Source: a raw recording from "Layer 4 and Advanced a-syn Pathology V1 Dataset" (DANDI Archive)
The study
The authors injected alpha-synuclein preformed fibrils, which seed Lewy-like aggregates, into mouse primary visual cortex (V1) and imaged neuronal calcium there, in layer 4 at 3-6 months and in another mouse line at a late stage. The file does not say whether this mouse received fibrils or was a control.

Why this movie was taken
It is one of many runs collected to follow V1 activity over months. This is a visual stimulation run (labelled DG, read as drifting gratings) in a live Scnn1a-Cre:GCaMP8s mouse 5 months after injection. Stimulus times are not stored. Two-photon imaging shows GCaMP8s, targeted mainly to layer 4 excitatory neurons; it brightens when they fire and does not label aggregates. Left: fluorescence. Right: dF/F of the same field against each pixel's 30th percentile in this clip, black 0% to white +52%; fine speckle is noise and embossed edges are tissue motion. The 59.6 s excerpt has 150 frames, 0.4 s apart, each averaging 4 raw frames (10 Hz), so faster events are blurred. Frames were rigidly aligned (largest shift 4 px) and smoothed; bleaching was not corrected. Scale is not recorded; orientation may be rotated or mirrored.

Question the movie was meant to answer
Which labelled cells, if any, change in brightness during the run, when and where, and do they change together or separately?

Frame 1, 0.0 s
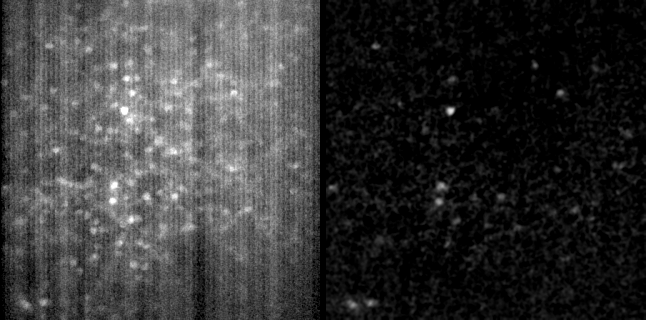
These are excitatory neurons in the primary visual cortex of a live mouse, mostly layer 4 cells carrying the calcium sensor GCaMP8s. In V1 generally, layer 4 receives visual input from the thalamus as well as dense input from neighbouring cortical cells. When a neuron spikes, voltage-gated channels admit calcium, which binds the sensor and brightens the cell body; the signal fades as calcium is pumped out and buffered. Drifting gratings normally drive each cell according to its preferred orientation, direction and place in the visual field, so a grating should recruit subsets rather than everyone. The wider study asks whether seeded alpha-synuclein aggregates alter this activity, but this mouse's treatment is unknown and aggregates are unlabelled.

At the start, activity is sparse. Dozens of small somata are visible by fluorescence, yet only one stands strongly above its own low level, with a close pair of cells and a few scattered others, including two near the tissue edge of the field, raised more weakly. The surrounding neuropil shows no general rise, which argues against a field-wide surge. These cells were probably firing just before or as the clip began, but one frame cannot reveal onset, stimulus drive or shared timing. Dark cells may be quiet, or steadily active and hidden by their own baseline.

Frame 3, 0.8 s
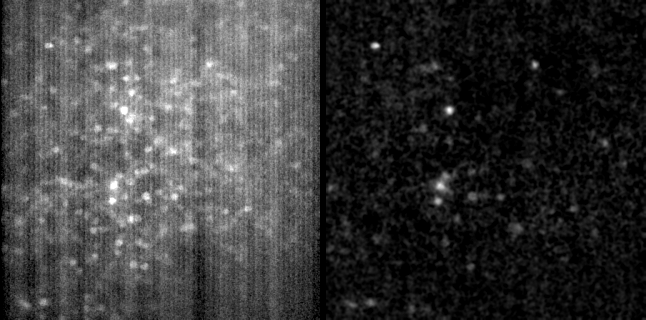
The active set is turning over cell by cell. An isolated neuron at the edge of the labelled group, only faintly raised at the start, brightens sharply within 0.4 s and stays bright, so it probably fired a short burst as calcium entered faster than it could be cleared. A second distant cell climbs more modestly. Meanwhile another neuron on that side fades by nearly half and one of the two edge cells dims while the other holds, as expected when some cells stop spiking and pumps and buffers remove calcium.

The strongest cell stays high, suggesting repeated spikes or slow decay from a large response. Beside the close pair, an adjoining spot switches on from near baseline by 0.4 s. The pair's upper member brightens with it inside a soft halo, while its partner rises less. The halo could be local dendrites and axons sharing that activity, or an out-of-focus neighbour.

The neuropil lifts by about 2.5% at 0.4 s and is partly down again by 0.8 s, perhaps helped by a slight image shift in that frame. Some shared input is plausible, but opposite changes in different cells argue against a single shared surge. Differing visual preferences could produce this, but so could spontaneous firing.

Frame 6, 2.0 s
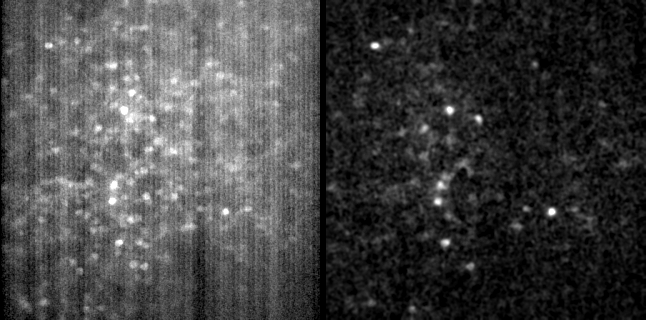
Several more neurons join the active set within about 0.8 s, while others drop out. A neighbour of the strongest cell and another neuron below the close pair begin faintly at 1.2 s and climb over successive frames, as calcium would build up during repeated spiking. A distant neuron instead jumps from near baseline to strong signal by 1.6 s and rises further, suggesting a brisker burst. In the pair, the lower partner now brightens and overtakes the upper, so the two probably fire on their own schedules.

The distant cell that had climbed modestly now fades, and the dimming edge cell keeps declining, while the strongest and the isolated neuron climb further, probably still firing. These nearly coincident onsets could reflect a grating reaching cells with matching preferences, or shared cortical input, but without stimulus times neither can be confirmed.

The neuropil lifts with them, from about 2% at 0.8 s to 4% at 2.0 s. No image shift accompanies this, so it looks like diffuse shared activity or a general brightness change and not tissue movement. The curved edge around a dark gap at 2.0 s remains unexplained.

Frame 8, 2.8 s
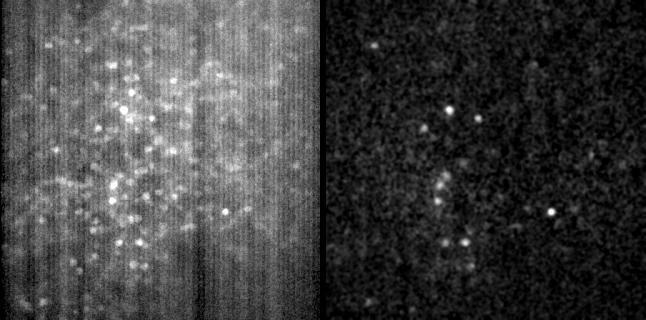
Calcium is now clearing from several of the recently active neurons, while at least one new cell fires. The isolated neuron at the edge of the group, bright since 0.4 s, loses about half its signal in 0.8 s, and the cell below the close pair fades over successive frames. Both probably stopped or slowed spiking, leaving pumps and buffers to lower calcium. Right beside that fading cell, a neuron that was at baseline at 2.4 s is bright by 2.8 s, as a short burst would produce. Such opposite changes in neighbours argue against a shared local swing in activity.

The strongest cell and the distant neuron that jumped at 1.6 s remain high. This long after their rise, continued spiking is more likely than slow decay alone. Both members of the pair dim, but the adjoining spot holds its signal as a compact, soma-sized body, so it is probably a third neuron rather than their neurites.

The curved edge has gone, but the neuropil is still lifted by about 4%, so the shared background outlasts the individual responses that are already fading beneath it.

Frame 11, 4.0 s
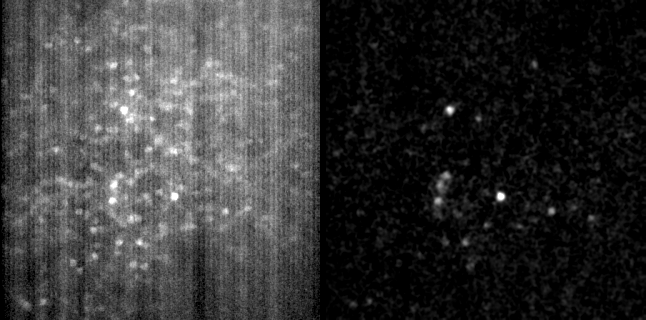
Most of the recently active neurons are now quieting together, while one new cell fires strongly. The distant neuron that jumped at 1.6 s, probably still spiking at 2.8 s, dims step by step to about half its signal, as expected when firing stops or slows and calcium is pumped out over about a second. The isolated neuron at the group's edge falls to near baseline. The strongest cell's neighbour and the cell that fired beside the fading one decline over the same period. The neuropil also loses its lift, from about 4% to its low level by 3.6 s, so less shared input is plausible, such as the end of a grating, but a spontaneous lull would look similar.

Against this decline, a neuron between the close pair and the distant cell goes from near baseline at 3.2 s to bright at 3.6 s and brighter still at 4.0 s, so its burst probably continued across both frames. The strongest cell stays high, and the pair with its adjoining cell stays moderately raised, so the quieting is selective rather than universal.

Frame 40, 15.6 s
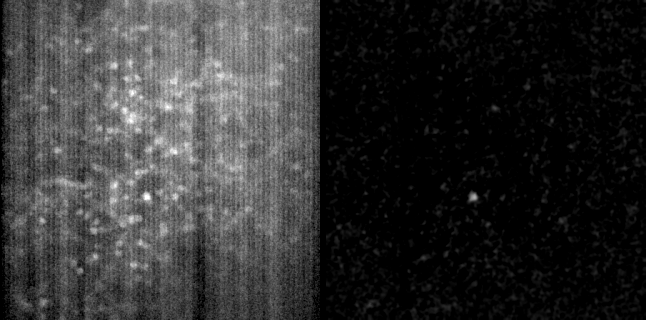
Three waves pass through the population, and activity hands over to a different set of neurons. A small one near 6.0 s adds a few cells, including one at the top of the group, to the strongest neuron. The largest comes at 9.2-10.4 s, when a scattered set of at least six neurons, most of them quiet until then, fires almost together; one had already fired at 2.8 s. They fade from 10.4 to about 13 s as calcium clears, and over the same seconds the strongest early cell, bright for ten seconds, falls to baseline by 11.6 s.

By the third wave, near 14 s, one neuron between the pair and the cell that burst at 4.0 s dominates. It was moderately raised from 7.6 s, jumps at 13.2 s, stays high to 14.4 s and is now fading, which suggests seconds of repeated spiking followed by slowing. A neighbour and two adjacent cells near the formerly strongest neuron respond only briefly.

The neuropil rises with each wave, by about 4, 6 and 2%, and sinks between them. With the lift at 2.0 s, the peaks fall 4 s apart, as repeated gratings might produce, although each wave recruits its own cells.

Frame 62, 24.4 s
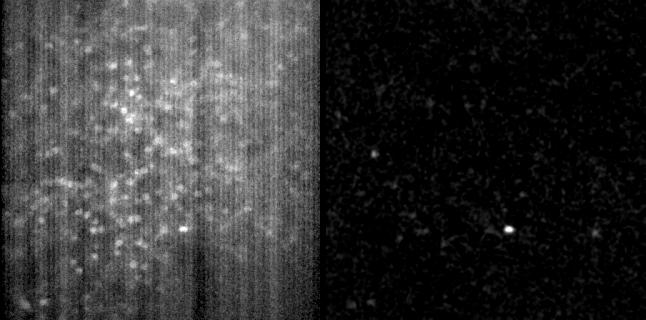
Two more waves pass, each recruiting its own cells, and then one neuron fires again almost alone. Near 17.6 s a weak wave raises a few neurons of the upper group and beyond, with a neuropil lift of about 3.5%, and subsides by 19.6 s. At 20.0-20.4 s a central neuron and a neuron beside the dark band then fire strongly, before the neuropil has risen. By 21.6 s a third cell on the opposite side of the labelled group, at baseline at 20.8 s, is very bright, and several cells in the upper cluster join at differing strengths. One upper cell gains by 22.0 s while its neighbour dims, and the central neuron is already fading, so the cells share a window rather than one time course.

The neuropil peaks at 22.0 s, by about 4%, and sinks by 23.2 s as most somata clear calcium. These peaks keep the 4 s spacing of the earlier ones, which favours a regular input over drift.

At 24.0-24.4 s the cell beside the dark band rebounds sharply, probably a fresh burst. It again fires near the neuropil's low point, as at 20.0 s, so it may lead a new cycle and not trail the old one. A distant neuron rises weakly.

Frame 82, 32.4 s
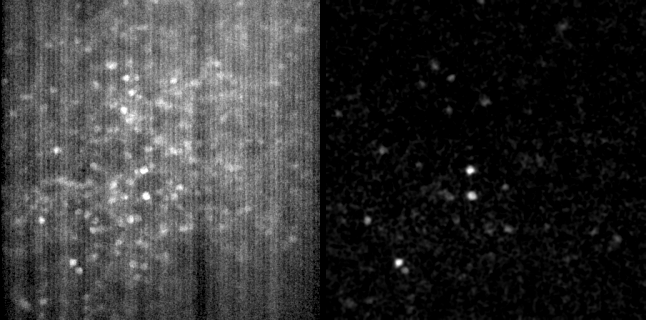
Two further waves pass through the layer 4 population. The first, at 25.2-26.4 s, is led by the lower member of a distant pair and another outlying neuron, both of which had fired in the 10 s wave, so the same cells can be recruited again. The cell beside the dark band fades through it, and the strongest early neuron returns weakly.

The second begins with a central neuron and the pair's upper member, both already bright at 28.0 s, near the neuropil's low point. Several cells in the upper cluster and one at the labelled group's edge join by 29.6 s. The early neuron and a neighbour of the central cell peak at 30.0-30.4 s, as the central neuron and an earlier upper responder fade. This staggering suggests separate spiking schedules within a shared window.

The neuropil peaks at 26.0 s and 29.6 s, by about 3.5 and 5%, and sinks between. The spacing of about 4 s continues, which suits repeated gratings, though stimulus times are missing.

As most somata clear calcium, the central neuron and the cell below it rise together from 32.0 to 32.4 s with no neuropil lift, probably a fresh joint burst at the start of the next cycle. The distant pair's upper member stays high while its partner fades, which suggests sustained firing in that one cell.

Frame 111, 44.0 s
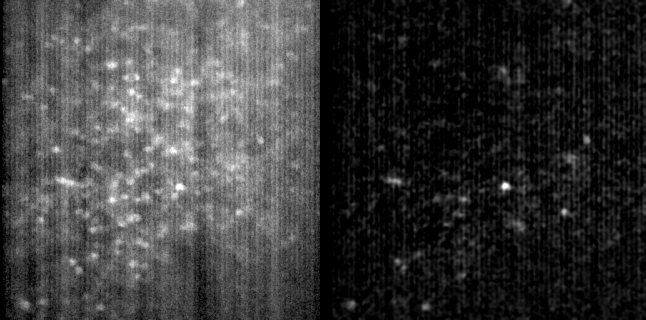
Three waves of different make-up follow one another. The first, near 34.0 s, is broad: many neurons brighten weakly to moderately while the central neuron, the cell below it and the distant pair's upper member are strong. The second, near 38 s, is sparse. The central neuron fires again from 36.4 s, with an upper-cluster cell and that same pair member, yet the neuropil lifts as much as before. So the diffuse signal does not simply count bright somata in this plane; it may carry incoming axons or cells above and below.

At 39.2-40.8 s the pair's upper neuron is the only strong signal. Several scattered neurons then fire by 41.2-41.6 s and more by 42.0-42.4 s as the neuropil lifts a third time. The early responders fade by 42.8-43.2 s, while a neuron beyond the dark band persists and an elongated structure at the group's edge peaks near 43.2 s. It resolves into two touching soma-sized bodies, so it is more likely neighbouring neurons than one dendrite. Neuropil peaks at 34, 38 and 42 s keep the 4 s spacing.

At 44.0 s a neighbour of the central neuron, already active at 41.6-42.0 s, jumps again. This is not the cell that rebounded at 24.4 s, which stays quiet. Striping marks tissue motion, but one isolated cell brightening points to a new burst.

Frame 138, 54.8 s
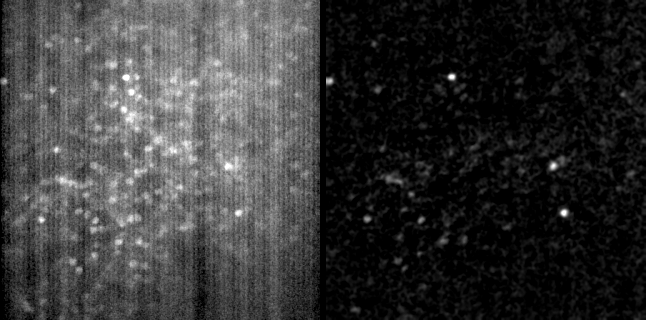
The population reaches its greatest activity, then hands over to a smaller set. By 45.2-46.4 s about a third of the most responsive neurons are bright together. They include two cells low in the group that brighten between 44.4 and 45.6 s, several neighbours, an upper-cluster cell and the neuron that jumped at 44.0 s. Nearly all dim by 48.0 s as calcium clears, though the two low cells stay high. The wave at 49.2-50.4 s is broader still and brings the largest neuropil lift of the recording so far, about 6%. Another low cell joins by 49.6 s, and an upper-cluster neuron, the early neuron and cells beyond the dark band respond too.

One body of the elongated structure peaks late, at 51.2 s, as it did after the 42 s wave. Two low cells stay bright to about 51 s, then fade. A neuron beyond the dark band strengthens by 52.4 s, while another there and the upper-cluster cell build over the next second. All three stay high to 54.8 s, suggesting sustained or repeated spiking, although the neuropil, which peaked again at 54.0 s, has sunk by 54.4 s.

The peaks near 46, 50 and 54 s hold the 4 s spacing. The cell beside the dark band that fired at 24.4 s does not join strongly.

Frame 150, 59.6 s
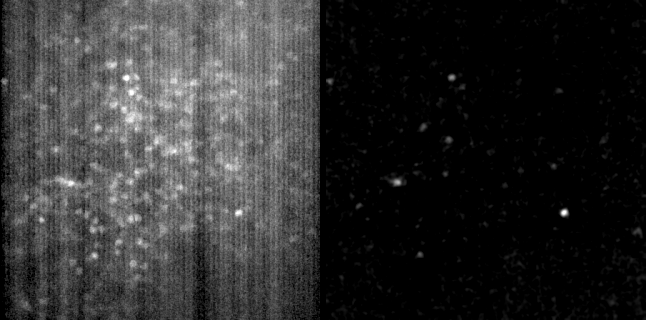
A further wave recruits part of the layer 4 population, then leaves one neuron dominant. The two cells beyond the dark band and the upper-cluster cell weaken by 55.6 s as a neuron low in the group bursts, just as the neuropil reaches its low point. The upper-cluster cell rebounds by 56.4 s, and the lower cell beyond the band recovers by 57.2-57.6 s. The neuropil lifts from 56.8 s, peaking near 57.6-58.0 s, when two central neurons appear, and largely sinks by 58.4 s.

One of the two bodies in the elongated structure brightens late, from 58.4 s to a peak at 59.2 s, as at 43.2 and 51.2 s, so it may receive later input or respond to another phase of the cycle. The lower cell beyond the band also jumps at 59.2 s, and at 59.6 s, with the field dark, it is the brightest, a probable fresh burst that drift cannot explain.

Over the minute the neuropil has lifted fifteen times, peaking close to every 4 s from 2 to 58 s. Repeated gratings are the likeliest pacemaker, though stimulus times are missing. Each lift recruits only part of the population: cells share windows but keep separate time courses.

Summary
Layer 4 excitatory neurons in V1 combine thalamic and local cortical input. When they spike, calcium enters and GCaMP8s brightens; as firing slows, pumps and buffers clear the calcium. Over this minute the field lifted fifteen times, close to every 4 s from 2 to 58 s, and each lift recruited only some neurons against a mostly quiet population. One early neuron stayed bright almost continuously until about 11 s and returned near 22, 26, 30, 34 and 50-53 s. A different scattered set fired at 10 s, one neuron dominated at 14 s, and broader groups followed near 22, 26, 30, 34 and 42 s. Activity peaked at 46 and 50 s, when about 25 of the 60 most active cells stood at least 15% above the field, against none to five in the quietest moments. An upper-cluster neuron became prominent from 29 s and again after 49 s.

The 4 s rhythm is strong evidence for a regular input, most likely the gratings. Three other stimulation runs of this set, from two other mice and from this mouse a month later, also have a 4 s component as their largest, though weaker; a spontaneous run from another mouse does not. In layer 2/3, neuropil responds to gratings more reliably than neighbouring cells do [PMC5519560], which would explain a steady lift above changing cells.

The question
The movie answers this largely. Many labelled somata change brightness, both together and separately: groups share the 4 s windows, but individual cells differ in which windows they join, when within a window they rise, and how long they stay bright. At 2.8 s the early neuron, the pair and scattered cells are active; by 15.6 s one different neuron dominates. Single cells stand out at 24.4, 44.0 and 59.6 s while most others do not follow, and opposite changes in neighbours exclude drift or motion as the whole explanation. The image shows no 4 s movement. Without stimulus times the movie cannot establish each cell's drive or tuning, and without treatment identity it cannot show any fibril effect.

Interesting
1. The neuropil lifts every 4 s, by about 2 to 6%. Uniform screen light reaching the detector is unlikely to be the main cause: it would add equally everywhere, yet the lift in the dim lower corner is about a sixth of that in the labelled centre, and its pattern changes between lifts. I am confident of the rhythm and fairly confident that the lifts arise in tissue; an arousal or vascular rhythm locked to the display is not excluded. Recover stimulus times, and compare with a blank screen and with the laser off.

2. The responding set changes over tens of seconds. Successive lifts share cells (mean correlation of activity about 0.5, partly carry-over of slow signals), but the resemblance is gone by about 24 s. Slowly changing stimuli, adaptation or behavioural state could explain this. The change is clear, the mechanism is not. Most layer 4 cells respond to some grating in other work [PMC7092962], so sparse recruitment here may reflect preference. Repeat randomised gratings while tracking running and pupil size.

3. Cells differ in timing within a cycle. Some start near the neuropil's low point, up to 2 s before its peak: the central neuron at 20.0, 28.0, 32.0 and 36.4 s, the cell beside the dark band at 20.0 and 24.0 s, and the central neuron's neighbour at 44.0 s. What looked like rebounds after a wave may therefore be early responses to the next cycle. One body of the elongated structure instead peaks about 1.2 s after the neuropil, at 43.2, 51.2 and 59.2 s. Onset and offset responses, or different grating phases, could produce this. Confidence is moderate for the early cells and low for the late one, with few repeats. Align many trials to stimulus onset at a faster rate, and use a z-stack to confirm that the elongated structure is two cells.

